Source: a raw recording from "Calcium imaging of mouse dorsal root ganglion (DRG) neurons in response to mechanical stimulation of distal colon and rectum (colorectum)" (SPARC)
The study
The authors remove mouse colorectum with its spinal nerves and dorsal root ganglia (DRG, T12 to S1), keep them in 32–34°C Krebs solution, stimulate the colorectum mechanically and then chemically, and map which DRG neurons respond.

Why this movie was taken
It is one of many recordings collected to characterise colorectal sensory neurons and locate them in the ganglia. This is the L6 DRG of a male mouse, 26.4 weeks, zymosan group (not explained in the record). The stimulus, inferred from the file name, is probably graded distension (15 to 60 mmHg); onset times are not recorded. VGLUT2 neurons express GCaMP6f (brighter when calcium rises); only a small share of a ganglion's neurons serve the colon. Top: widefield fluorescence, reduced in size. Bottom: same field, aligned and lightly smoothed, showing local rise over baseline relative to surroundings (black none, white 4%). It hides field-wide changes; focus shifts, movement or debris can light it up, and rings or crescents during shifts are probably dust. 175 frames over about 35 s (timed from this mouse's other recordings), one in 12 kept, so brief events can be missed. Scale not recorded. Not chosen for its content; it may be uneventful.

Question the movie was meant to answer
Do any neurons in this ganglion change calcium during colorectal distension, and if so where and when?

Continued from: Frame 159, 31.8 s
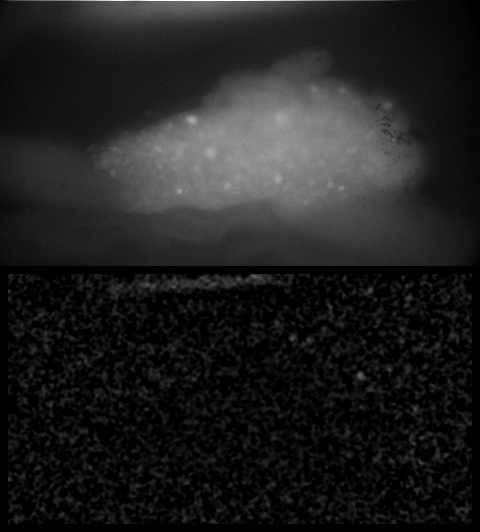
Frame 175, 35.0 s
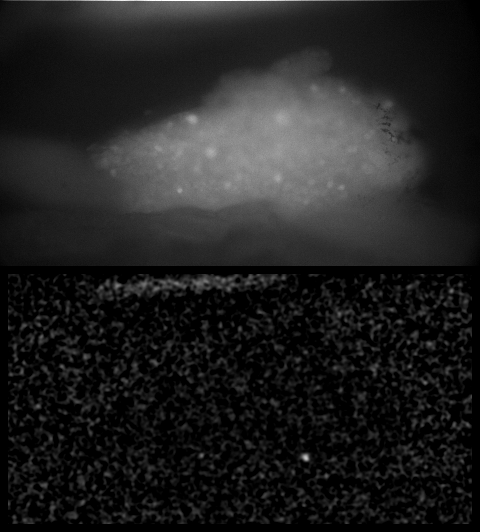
The neurons that stopped together stay silent for about three seconds, then the lower-margin neuron has probably fired as the recording ends. The cell toward the debris-covered end and the upper-lobe pair are at noise level by 32.4 s and do not return, so calcium clearance is complete. Their next bout, due near 32.7 s if the rhythm had held, is missing. The ganglion is about as sharp as when they fired near 23 s, so focus loss is a poor explanation. That weakens a steady contraction rhythm and suits a finished series of four distension steps.

The lower-margin site shows nothing at 34.4 s but a compact, soma-sized rise at 35.0 s, without crescents. That fits a spike burst in the place active near 4.8, 9 and 20.3 s, although it rests on one strong frame. These times do not follow the four bouts, so this cell is probably spontaneously active or driven by something else.

Overall, a few L6 neurons very probably change calcium with distension. Two other distension recordings from this ganglion show the debris-end site active in four bouts at nearly the same times, and three shear-flow recordings show no such pattern. A pressure record would still be needed to prove it.

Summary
The L6 ganglion houses sensory somata wrapped by satellite glia. In other work, colonic stretch opens mechanosensitive channels, spikes invade the soma, and voltage-gated channels admit the calcium that GCaMP6f reports. Here most VGLUT2 neurons stayed flat and a few very probably fired, in two patterns. One neuron toward the debris-covered end was active in four bouts of about 4.5 to 5.6 s (7.2–11.7, 13.9–18.5, 20.1–25.3 and 26.4–32.0 s), averaging 4–5% above baseline in the first two and about 9% in the last two. Small neighbours joined it. One upper-lobe neuron joined weakly in the second bout and strongly in the last two; its partner was brief in the first and clear in the last two. Each bout ended as calcium clearance would produce, and about three quiet seconds followed the last. Other cells fired without following the bouts: one at the lower margin near 4.8, 9.3, 20.5 and 35.0 s, one at the upper margin from 12.5 to about 15 s, and probably one in the central ganglion. The tissue shifted repeatedly, so weaker spots remain uncertain.

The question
Largely answered: yes, probably. The debris-end neuron and at least one upper-lobe neuron very probably changed calcium during distension. Their four bouts match the four 5 s steps (15 to 60 mmHg) of a published protocol in this kind of preparation (PMC6513768). Two other distension recordings from this ganglion show the debris-end site active at nearly the same times, and three shear-flow recordings show no such pattern. Displacement is a poor explanation: no rings accompanied the first bout, the cells outlasted the crescents at 24.7 and 31.2 s, and they brightened from 27 to 31 s while defocus dimmed sharp bright somata. The lower- and upper-margin cells fired at other times and also under shear flow, so they are probably spontaneous or otherwise driven. Pressure and onset times were not recorded, so the link to each step is inferred.

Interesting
1. The debris-end neuron responded in all four bouts, and more strongly in the last two; the strong upper-lobe neuron appeared only from the second. If pressure rose in order, the first would be a low-threshold afferent and the second would have a higher threshold. I am fairly confident of the recruitment order and less of the pressures. Repetition could also sensitise the endings. Synchronised pressure recording, with equal and shuffled steps, would separate these.

2. The close pair near the upper lobe rose and fell differently (27–31 s) yet stopped together. They may share a target but differ in adaptation, or influence each other through satellite glia. I have moderate confidence in two cells and little in coupling. Faster, higher-resolution imaging, colonic retrograde tracing and gap-junction blockers would test it.

3. The ganglion was displaced during the third and fourth bouts (20–24.5 and 26.3–31 s), and briefly the other way near 13.3 s, between the first two. A distended gut pulling on its nerve could explain movement and firing together, but contractions could too; my confidence is moderate. Colon video, nifedipine to relax the muscle (checking its direct effect on neuronal calcium channels) and a calcium-insensitive reference fluorophore would help.

